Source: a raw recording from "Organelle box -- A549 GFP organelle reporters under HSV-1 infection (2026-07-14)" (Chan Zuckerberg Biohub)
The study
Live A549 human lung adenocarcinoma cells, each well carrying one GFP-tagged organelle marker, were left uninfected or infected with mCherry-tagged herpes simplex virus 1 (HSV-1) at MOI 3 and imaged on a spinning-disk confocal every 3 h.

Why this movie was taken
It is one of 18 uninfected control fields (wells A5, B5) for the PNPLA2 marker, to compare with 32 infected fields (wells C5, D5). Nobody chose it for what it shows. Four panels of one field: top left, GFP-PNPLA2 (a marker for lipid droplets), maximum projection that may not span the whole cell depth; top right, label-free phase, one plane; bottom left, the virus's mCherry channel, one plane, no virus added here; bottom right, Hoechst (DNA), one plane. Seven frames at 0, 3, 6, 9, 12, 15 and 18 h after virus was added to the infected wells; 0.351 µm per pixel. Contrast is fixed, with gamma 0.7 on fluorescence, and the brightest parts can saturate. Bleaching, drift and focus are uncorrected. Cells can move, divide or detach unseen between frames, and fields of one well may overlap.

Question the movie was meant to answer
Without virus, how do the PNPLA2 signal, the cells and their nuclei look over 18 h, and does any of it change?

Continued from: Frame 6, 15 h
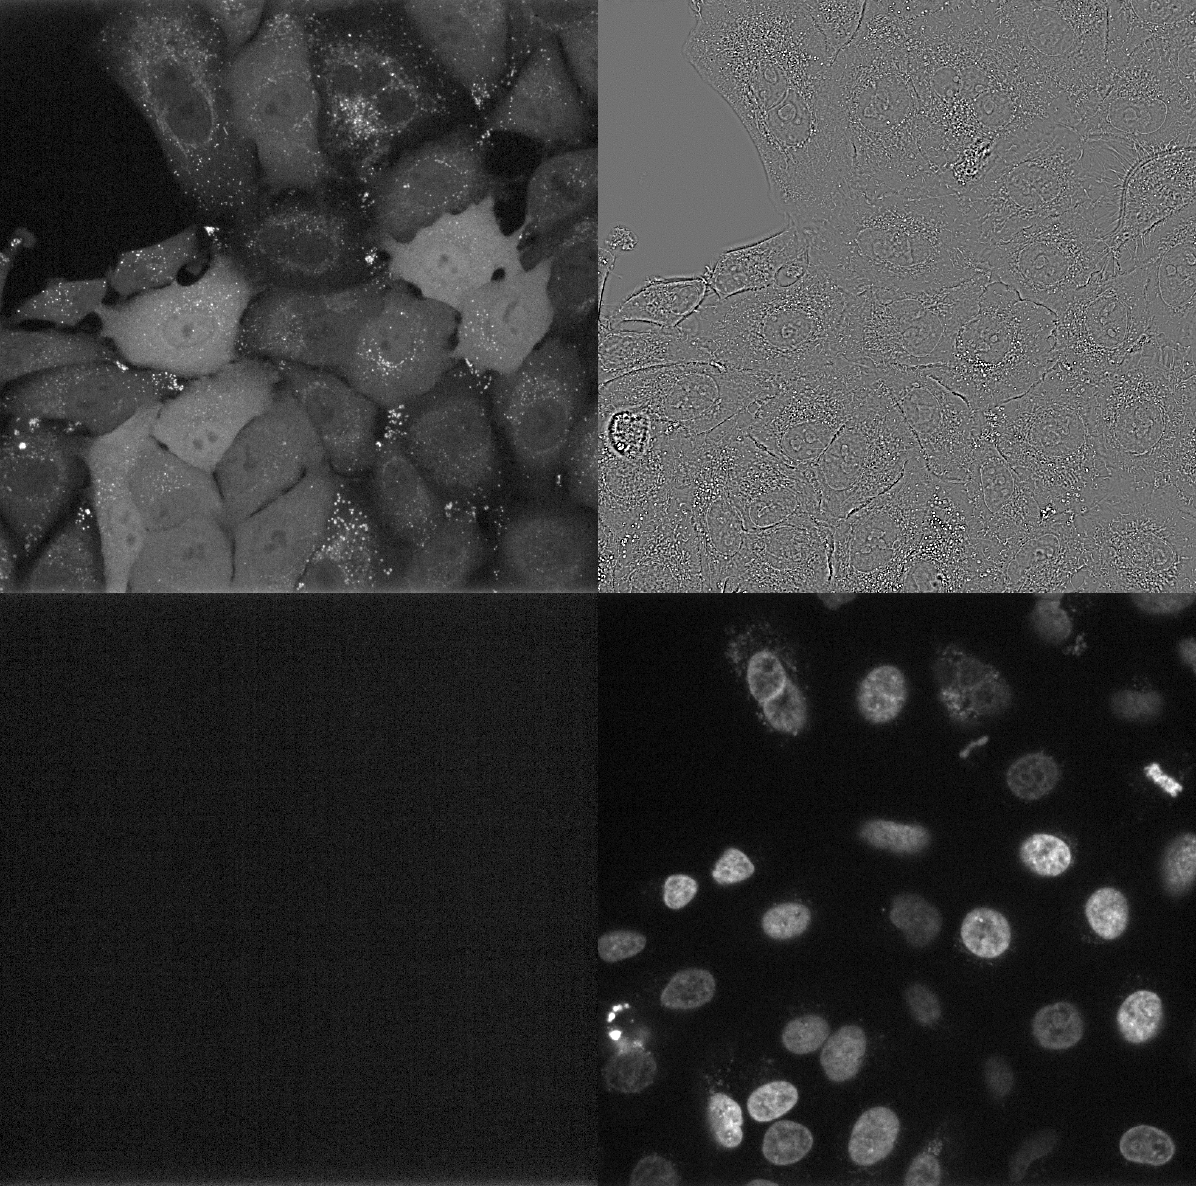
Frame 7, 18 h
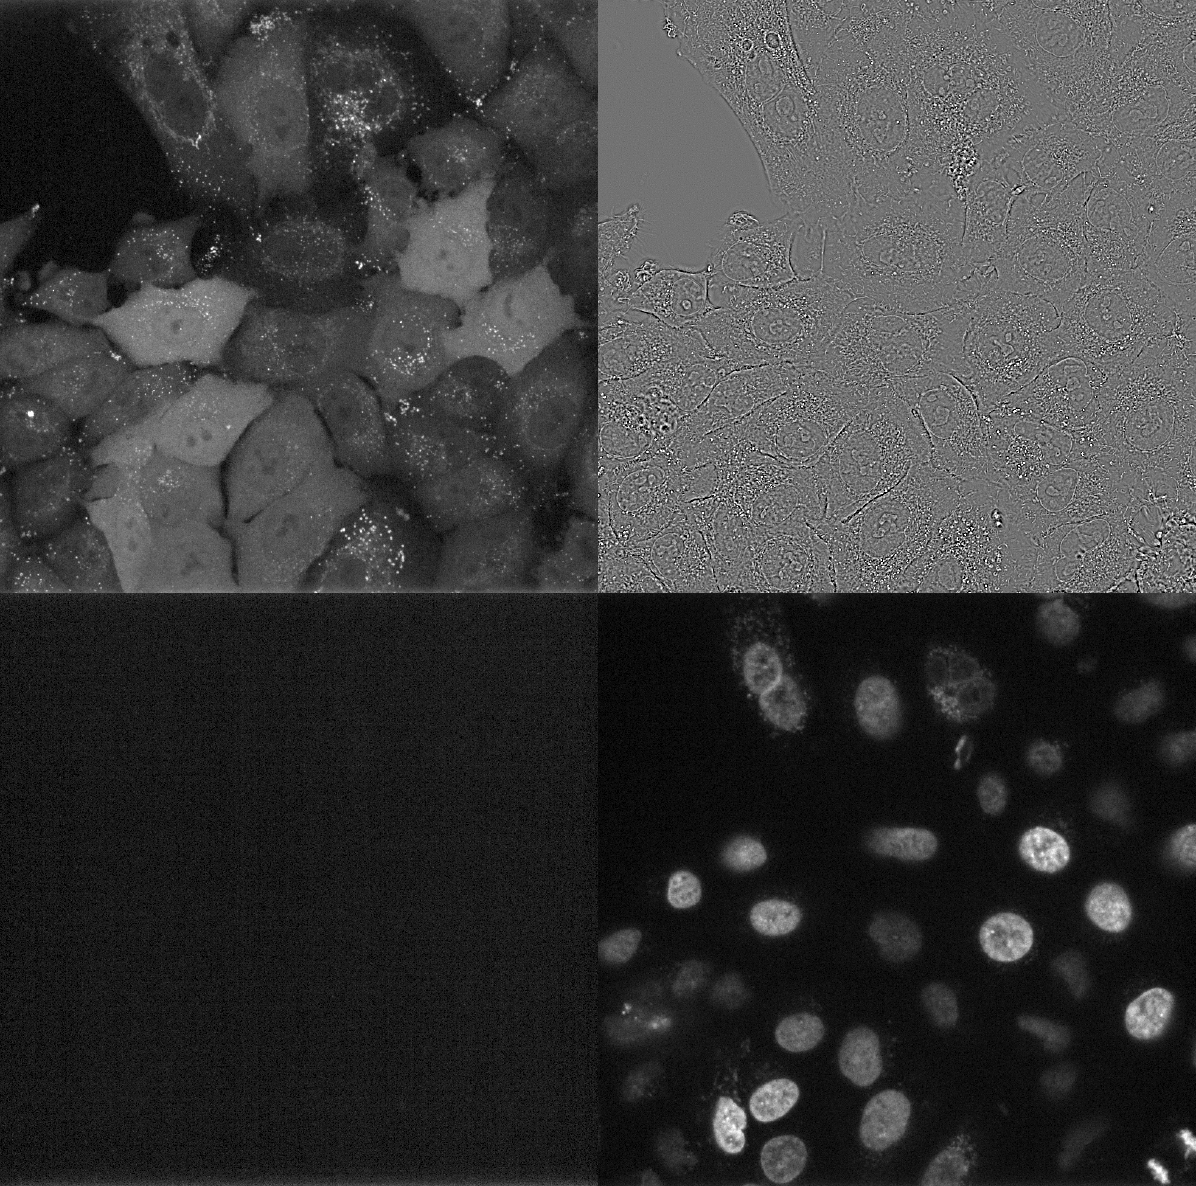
Division has become widespread in this uninfected field. A cell at the lower right corner is in late anaphase or telophase: two dense, roughly parallel Hoechst bars, about 15 µm apart, replace its interphase nucleus, so spindle forces have parted the sister chromatids. The metaphase cell near the upper right edge has evidently finished: its plate is gone, two dim, smooth nuclei lie nearby, and respreading cells have closed the surrounding gap. At least three other interphase nuclei have given way to smaller pairs, beside the trinucleate cell, above the apoptotic site and at the right, probably by unseen divisions.

The apoptotic cell has lost its compact, vesicle-packed body. Only dim Hoechst fragments remain, within or over a flattened, vesicle-rich cell, suggesting breakup and perhaps engulfment by a neighbour.

PNPLA2 remains both diffuse and punctate, with large puncta in the bottom-edge cell and a cluster in the trinucleate cell. Bright puncta are as sparse as at 15 h and about 40% fewer than at 0 h. mCherry stays at background, so proliferation, isolated death and a loss of bright PNPLA2 puncta all occur without added virus.

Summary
In these uninfected A549 cells, PNPLA2 begins the breakdown of stored triglyceride. Its GFP tag occupies a diffuse pool and puncta, probably lipase on droplets, and the balance differs between neighbours. Cells protruded, flattened and met, fastest between 3 and 6 h, and closed most of the central gap, while the outer left edge stayed open. Bright puncta fell by about 30% from 0 to 6 h, held until 12 h, then dropped again by 15 h, ending about 40% below the start. They later stood out mainly in the trinucleate cell and a bottom-edge cell.

One vesicle-packed cell, already abnormal at 0 h, rounded up by 9 h with beaded chromatin, almost certainly from apoptosis, and was reduced to dim Hoechst fragments by 18 h. Other cells kept proliferating: a probable division at 9 h, a mitotic cell at 12 h, metaphase at 15 h, late anaphase or telophase at 18 h, and several paired nuclei suggesting unseen divisions, including the former spindle cell's. The 3 h sampling missed most transitions.

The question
The movie answers this partly. Without virus, most cells stay attached, spread and divide. Most nuclei remain smooth and oval, apart from mitotic, multinucleate and dying cells. PNPLA2 does change: both pools persist, but bright puncta decline. The same decline appears in three other uninfected fields from both control wells, by 14 to 55% over 18 h, so infected fields must be compared with time-matched controls. Uniform bleaching does not explain the early part, because diffuse PNPLA2 in the brightest cell is steady to 12 h; it then falls about 13%, so bleaching may add to the late part. Focus, a partial-depth projection, flattening and cells entering or leaving still prevent reading it as droplet loss. mCherry stays at background in every frame, whereas an infected field brightens strongly in that channel. One field cannot set a death or division rate, so all 18 controls are needed.

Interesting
1. Puncta decline early while cells spread and flatten. Cells may be consuming stored lipid, or releasing PNPLA2 from droplets. The response is not uniform: the binucleate cell loses more than half its bright puncta, while the trinucleate cell dips at 6 h and recovers. I am confident of the decline, but unsure of its cause. Blocking this lipase with G0S2 raises triglyceride in oleate-loaded A549 cells (PMC4695060), so lipolysis can matter here. Full-depth stacks with a neutral-lipid dye, with and without the human PNPLA2 inhibitor NG-497 (PMC9011347), could separate these, with reduced illumination to test bleaching.

2. The binucleate and trinucleate cells show no division in the sampled frames and may be arrested polyploid cells. Persistence is clear; arrest is a guess. Their cytoplasmic Hoechst specks do not mark arrest, because several single-nucleus cells carry them too. In the trinucleate cell the specks share a region with the PNPLA2 cluster but match it poorly spot by spot, so they are probably a different organelle, such as lysosomes or mitochondria. EdU and p21 staining would test arrest, and organelle markers would identify the specks.

3. Apoptotic fragments end within or over a flattened, vesicle-rich cell at 18 h. A neighbouring carcinoma cell may have engulfed them; cancer cells can take up dead neighbours (PMC6695441). My confidence is low to moderate, because overlap could look the same. A granular body with a Hoechst-positive streak stays beside the trinucleate cell from 3 to 18 h and may be an older corpse remnant. Minute-scale three-dimensional imaging with membrane and pH-sensitive corpse labels would decide.

